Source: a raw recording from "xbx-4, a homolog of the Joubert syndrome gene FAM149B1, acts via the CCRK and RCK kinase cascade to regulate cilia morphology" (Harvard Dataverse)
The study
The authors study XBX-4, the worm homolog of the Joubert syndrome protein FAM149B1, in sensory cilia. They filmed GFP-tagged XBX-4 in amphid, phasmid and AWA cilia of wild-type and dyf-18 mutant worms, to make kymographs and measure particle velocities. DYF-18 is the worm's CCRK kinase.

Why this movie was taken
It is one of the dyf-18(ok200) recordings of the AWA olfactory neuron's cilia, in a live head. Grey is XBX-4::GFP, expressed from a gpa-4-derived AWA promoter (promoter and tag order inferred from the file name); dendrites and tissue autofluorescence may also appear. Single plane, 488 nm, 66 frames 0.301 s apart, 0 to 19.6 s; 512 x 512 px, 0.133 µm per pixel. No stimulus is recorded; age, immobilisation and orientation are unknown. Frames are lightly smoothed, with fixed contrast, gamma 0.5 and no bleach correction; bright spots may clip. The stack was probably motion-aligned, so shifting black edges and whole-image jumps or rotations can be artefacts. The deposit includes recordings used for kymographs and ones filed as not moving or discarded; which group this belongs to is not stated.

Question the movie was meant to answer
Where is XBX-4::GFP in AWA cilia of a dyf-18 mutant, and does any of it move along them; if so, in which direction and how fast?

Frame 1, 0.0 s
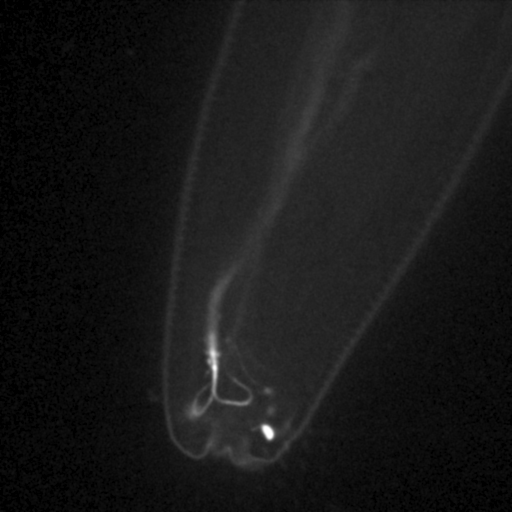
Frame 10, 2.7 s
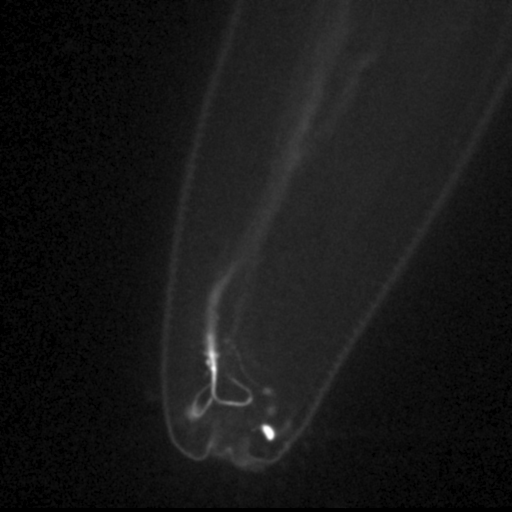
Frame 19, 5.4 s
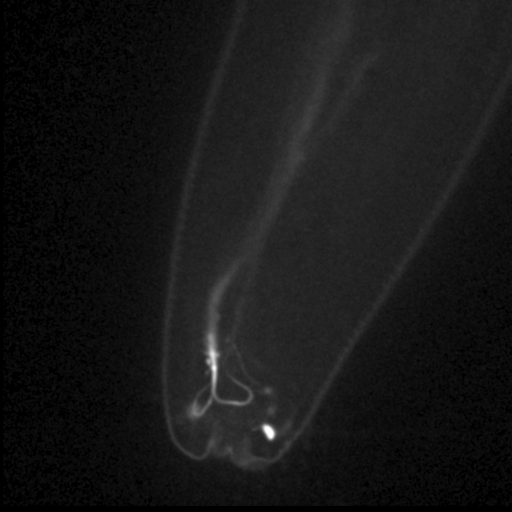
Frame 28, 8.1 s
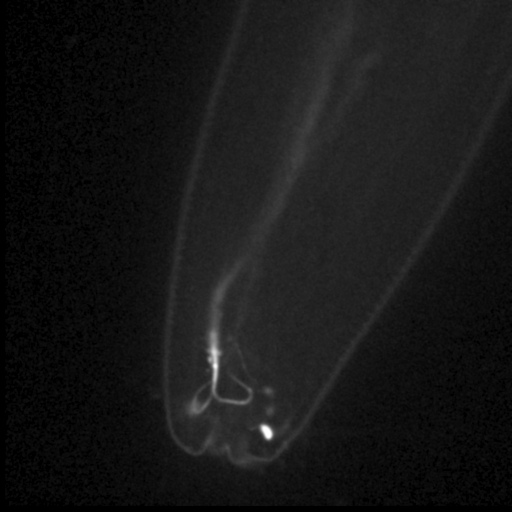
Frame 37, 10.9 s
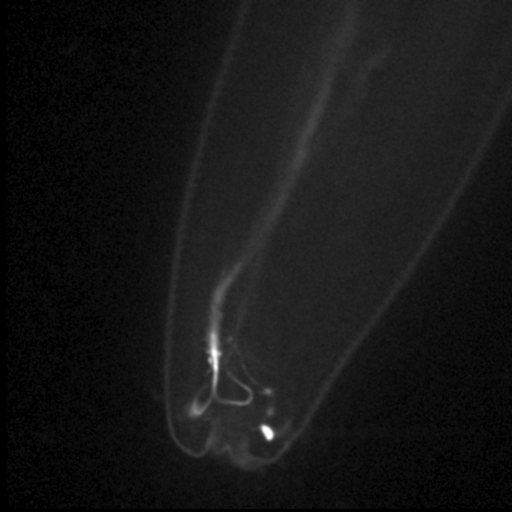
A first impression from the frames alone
Bright XBX-4 patches travel outward at about 0.3 µm/s while fainter signals return faster. Seen: patches on the looped process move away from the base at about 0.2-0.6 µm/s (mean about 0.3), keep their order and round the bend. Fainter signals move inward at about 0.8-0.9 µm/s on this process and about 1.2 µm/s on the other. Established: anterograde IFT in other worm cilia runs at about 0.75-1.2 µm/s, so only the outward leg is clearly slow. Inference: these could be oversized or jammed XBX-4 trains, a hindered or mixed-motor state without DYF-18, or moving membrane swellings that carry diffuse XBX-4. The last would not be IFT at all. A second dyf-18 recording showed faster outward traffic, so genotype alone does not set this speed.

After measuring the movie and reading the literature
Slow outward ciliary traffic in one dyf-18 animal
In one recording of a worm lacking the kinase DYF-18, three well-tracked bright spots of the ciliary protein XBX-4 crept outward along smell-neuron cilia at about 0.3 micrometres per second while fainter material returned faster, but another mutant animal showed outward traffic at 0.6 to 1.0, and no wild-type cilium here could be measured.

The cause of the slow traffic cannot be tested here: neither wild-type movie gave readable streaks (0 of 2), and there is no IFT, motor or membrane marker. What follows is one animal.

In this dyf-18 worm XBX-4 moves both ways along two AWA processes. On the looped process, kymographs on a path that follows the moving head show bright spots that leave the proximal part, round the outer bend and continue up the recurved arm. Two spots followed for 17-20 s averaged 0.29 and 0.27 um/s, at 1.4 and 1.8 times the local median brightness; two fainter streaks gave about 0.24 and 0.29. On the other process one spot nearly stood still for seven seconds and then went round the tip at about 0.5 um/s. The process kept its length and landmarks stayed put while the spots crossed them, so head movement and stack alignment do not explain it.

Fainter signals move inward. Two lines on the arm fit -0.7 to -0.8 um/s, one strong and one only about 2 SD; filtered directional energy instead peaks at -1.0 to -1.3. Inward speed is therefore about 0.7-1.3, still faster than outward. Fast outward particles were not found, but the simulated control shows adequate sensitivity in only two of three loop segments.

The spots are bright and compact, about 0.6 um long, and the process is not measurably wider there. That does not support oversized or jammed trains, and a small unresolved swelling stays possible. Motor-driven transport is my best reading at about 65%.

The other mutant recordings count against a genotype explanation. In 001 outward tracks run at 0.6 um/s near the base and 0.9-1.0 further out, with inward streaks near -2.5, at the edge of my range. In 036 weak outward traffic runs at 0.4-0.6 and inward traffic is no faster. 029 was unreadable. The 0.3 um/s class thus repeats clearly in 0 of 5 movies, and the asymmetry in 1 of 3 other dyf-18 movies. Slowing of this one animal, by cold, anaesthetic or poor health, is as natural an account as loss of DYF-18.

The paper could not be opened; its record says XBX-4 velocities in dyf-18 AWA cilia were quantified. The nearest paper I opened, PMC11593760, describes IFT in the AWA stalk. By title only, dyf-5 loss slows kinesin-2 and CCRK regulates kinesin-2 motility. This is a real movement, probably an ordinary case of a known kind. Kymographs from many mutant and wild-type animals, with an IFT-B marker and a membrane filler, would settle it.

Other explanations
What the patches are (shares sum to 100 with the 65% above):
1. Moving varicosity or membrane swelling carrying diffuse XBX-4, 20%. For: isolated bright patches, variable slow speed. Against: width 0.97-0.99 of median, but about 1.35x the diameter in a sub-resolution cilium could give 1.8x brightness unseen. Not excluded.
2. Vesicle-type transport in an ectopic branch rather than ciliary IFT, 10%. PMC11593760 reports AWA IFT in the stalk and very rarely in thin branches, and ectopic base branches when IFT is lost; the looped process is not shown to be axonemal.
3. Imaging or motion artefact, including alignment, whole-cilium sliding, or a focal intersection sweeping along a tilting cilium, 5%. Against: movement in frames 1-36, constant path length, static landmarks, different speeds at once, both directions at once, compact spots.
Why slow (a separate question, not resolved): loss of DYF-18, or the state of this one animal (cold, anaesthetic, health, light). Same-genotype 001 is faster in both directions, although its inward value is at the edge of the tested range, which favours an animal-wide slowing over a purely outward defect.

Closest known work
Nearest paper opened: PMC11593760 (passages read): IFT component OSM-6 moves in the AWA stalk, very rarely in thin branches. Same: IFT-type movement in AWA cilia. Differs: OSM-6 not XBX-4, kinesin mutants not dyf-18; its AWA speeds are in tables not seen. Left as new: slow bright XBX-4 clusters with faster return, in one dyf-18 animal, and possibly already in the authors' velocity data.
PMC9391949 (passages read): AWA cilia in dyf-18(ok200), DYF-18 upstream of DYF-5; no IFT speeds in passages seen.
Source, Maurya and Sengupta 2021 (PMC8692433): tried, not open.
Burghoorn et al. 2007 (PMC1855366): tried, not open; by title, dyf-5 mutation reduces kinesin-2 speed.
Yi et al. 2018, Traffic: not opened; by title, MAK and CCRK regulate kinesin-2 motility in C. elegans neuronal cilia. Probably the closest.
PMC11217292 (passages): dyf-5 mutations suppress hyperactive OSM-3. PMC12158429 (passages): DYF-5 and DYF-18 cited as length regulators. PMC13126320 (passages): xbx-4 behaviour, no transport seen. PMC11917482 (passages): dyf-5 and DLK-1 abundance. PMC9203973: no match for DYF-5/DYF-18/CCRK.

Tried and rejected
Could processing make it? The 040 file is single frames (no time averaging stated), a single plane, lightly smoothed, with gamma 0.5, which I inverted; black-level clipping could shift the 1.4-1.9x intensity ratios but not create moving streaks. Author alignment: rejected by path registration, static landmarks and motion in frames 1-36. A single plane means a focus sweep remains a small possibility. My temporal high-pass sharpens fast signals; shuffled time was used as its control, and the inward signal is weak without it. 001 is a mean of 3 raw frames, so brightness is not compared between movies.
Resolved swelling: not found. Fast outward traffic: not found, positive control works at 10% contrast in two loop segments only. First left path jumped to the wrong ridge, redone. First multi-movie run returned nothing, rerun. The 'distal' path in 001 left the crop and was discarded. Tracking of two proximal streaks failed. Wild-type comparison failed: no readable streaks.

